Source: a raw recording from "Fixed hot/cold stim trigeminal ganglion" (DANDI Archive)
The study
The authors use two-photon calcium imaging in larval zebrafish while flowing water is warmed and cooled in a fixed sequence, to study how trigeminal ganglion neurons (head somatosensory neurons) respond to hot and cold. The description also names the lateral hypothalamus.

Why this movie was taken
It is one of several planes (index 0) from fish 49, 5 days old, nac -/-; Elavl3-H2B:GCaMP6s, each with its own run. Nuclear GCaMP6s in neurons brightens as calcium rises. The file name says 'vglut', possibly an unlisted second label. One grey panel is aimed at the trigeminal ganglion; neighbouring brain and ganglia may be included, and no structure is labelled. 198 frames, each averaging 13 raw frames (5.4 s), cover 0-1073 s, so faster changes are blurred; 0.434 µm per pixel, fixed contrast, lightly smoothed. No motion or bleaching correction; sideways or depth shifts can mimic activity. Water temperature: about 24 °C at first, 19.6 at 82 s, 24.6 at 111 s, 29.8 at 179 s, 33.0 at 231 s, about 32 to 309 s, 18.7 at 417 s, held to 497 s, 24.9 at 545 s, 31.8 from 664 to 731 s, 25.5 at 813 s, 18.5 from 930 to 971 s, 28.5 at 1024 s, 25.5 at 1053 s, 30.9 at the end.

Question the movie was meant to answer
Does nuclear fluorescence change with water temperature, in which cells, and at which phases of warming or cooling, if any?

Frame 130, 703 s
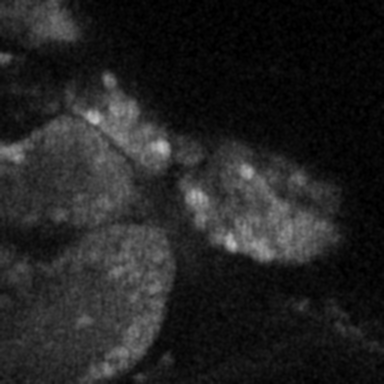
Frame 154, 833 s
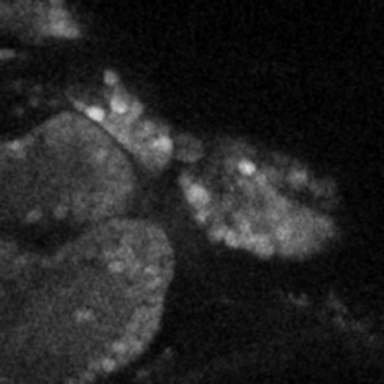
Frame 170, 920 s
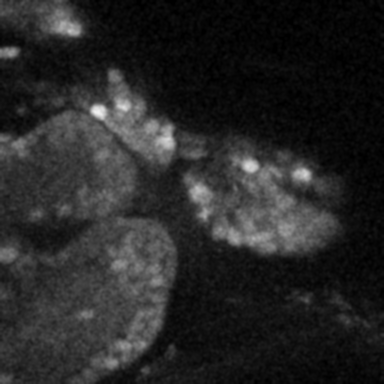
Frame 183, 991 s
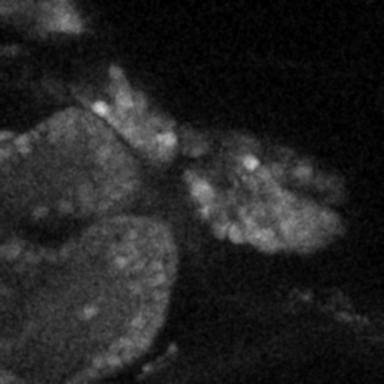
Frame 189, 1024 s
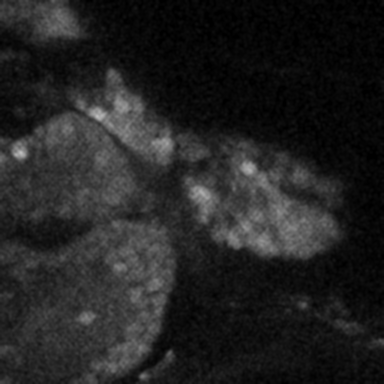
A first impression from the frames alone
Same water temperature, different calcium level depending on thermal history. Seen: the round nucleus is clearly bright at 822-888 s, when the water lingers near 25 °C after a warm hold, yet close to its neighbours at 0-27 s (24 °C) and at 550-577 s (about 25 °C reached by rewarming). The raised state lasts over a minute while cooling is very slow and while the touching deeper neuron has already faded. Its onset also varies: about 22 °C in the first cooling, 27 °C in the second, and by about 25.5 °C in the third. Inference: the cell carries a slow memory of recent warmth, so its calcium is not a thermometer reading. Indicator decay alone would probably not hold the signal this long.

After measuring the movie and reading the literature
Cold-responsive cell's signal differs at equal temperature
In one fish larva, one cold-responsive spot was about 40% brighter in 25 °C water reached by cooling from 32 °C than in 25 °C water reached by warming from 18 °C; this fits ordinary cold-receptor adaptation better than a dedicated memory of warmth, and it was seen lasting in only 1 of 16 cold-responsive spots counted.

What speaks against a broad claim comes first. The lasting bright state is found in 1 of 16 cold-responsive spots in this plane and cleanly in 0 of 5 other movies. Each thermal history occurs once. The test that would decide it, repeated 25 °C holds after warm and cold, cannot be run here.

Within that limit, the observation stands. After gamma correction and registration, the spot measures 1.49 at the start (24.4 °C), 1.43 on the plateau reached by rewarming (25.3 °C), and 1.99 after the warm hold (24.9 °C). Water was falling at the same slow rate in the first and last, so neither temperature nor its slope sets the signal. The comparison with the rewarmed plateau survives four references. The one with the start vanishes with one neighbour as reference and reverses with another; both neighbours had brightened lastingly.

Could the making of the movie produce it? Averaging over 5.4 s and smoothing cannot create a 100 s difference. Fixed contrast clips the brightest frames near 420 s, not the 25 °C values. A single optical plane could, through depth shift, but brain texture barely changes (0.95) while the cell brightens about 40%, and frames at the same lateral shift show a dim cell. Smoothing does blend the two lobes of the spot, so 'one neuron' is not proven. Indicator decay is too short, about 12 s in the touching neuron.

The best account is an adapting cold receptor. A model using how far the water lies below its 80 s running average explains the trace about twice as well as a static threshold (R2 0.70 against 0.34; shifted controls at most 0.14) and predicts the three 25 °C levels to within 0.06. Onset moves accordingly: 21.7 °C after a stay near 24 °C, 27-26.5 °C and 25.6 °C after 32 °C. Thus 'not a thermometer' is supported; 'memory of recent warmth' reduces to adaptation over about a minute.

The model fails in three places: a rise to 2.06 in constant 32 °C water, a first cooling response larger than predicted, and lower values than predicted at 890-970 s, when the cell did not respond to further cooling. Ongoing activity loosely tied to temperature remains a serious rival. Cause and channel are untested.

The nearest opened work models exactly such hysteresis in mouse cold endings; relative coding of cooling is reported in mouse cortex. What remains new is an instance in one fish cell. The record reports no such result and no source paper was found.

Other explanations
1. Ongoing or bistable activity only loosely tied to temperature (about 22%). For: an equal rise at constant 32 °C; flat level in 835-935 s while water falls 6.5 °C. Against: the three main responses follow coolings, and shifted-temperature controls fit poorly.

2. Another modality, or mixing of two overlapping nuclei (about 8%). For: two lobes at 398 s. Against: A and B largely move together.

3. Depth or lateral shift (about 7%). For: movement follows temperature; N1 and N2 change lastingly; with N2 or N1 as reference the difference from the start vanishes or reverses. Against: brain texture correlates 0.95 between 740-800 s and 835-890 s while A rises about 40%; at the same lateral shift at 648-670 s A is 1.15-1.45. Depth itself cannot be measured in one plane.

4. Indicator decay alone (about 3%). Decay is about 8 s in A on rewarming (4 points) and 11-12 s in D, too short for 100 s. A's own 37 s decay at 18.5 °C may include activity.

5. Direct temperature effect on the indicator: does not apply at matched temperature (inference).

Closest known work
PMC4591370 (opened, passages), the nearest: a model of mouse corneal cold endings. Same: slow desensitisation makes firing at a given temperature depend on the recent past, with explicit hysteresis and adaptation to steady temperature. Differs: mammalian endings and electrical firing. What is left as new is only an instance in one larval zebrafish cell, with a longer raised state than its neighbours.

PMC9946826 (opened, passages): mouse cortex. Same: cooling coded as change relative to the adapted temperature; transient and sustained cool cells coexist; it says this agrees with primary afferents. Differs: cortex, stimuli of seconds.

Fujita et al. 2013, 'Ambient temperature affects the temperature threshold for TRPM8 activation': title only, as a reference in PMC4591370; the id tried was not open.

PMC11603155 and PMC9635662 (not opened, openings only): C. elegans AFD, threshold set by experienced temperature; different animal and warm-activated.

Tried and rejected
Two early registrations gave poor or sticky shifts, replaced by band-passed windowed correlation. Matrix factorisation did not split the two lobes cleanly. Automatic cross-movie counts are swamped by movement. N1 and N2 references judged unsuitable but reported because they go against the claim. Static temperature threshold rejected as sole explanation (R2 0.34 versus 0.70). Correction: the first version worded the repeat count ambiguously; it is 0 of 5 clean.

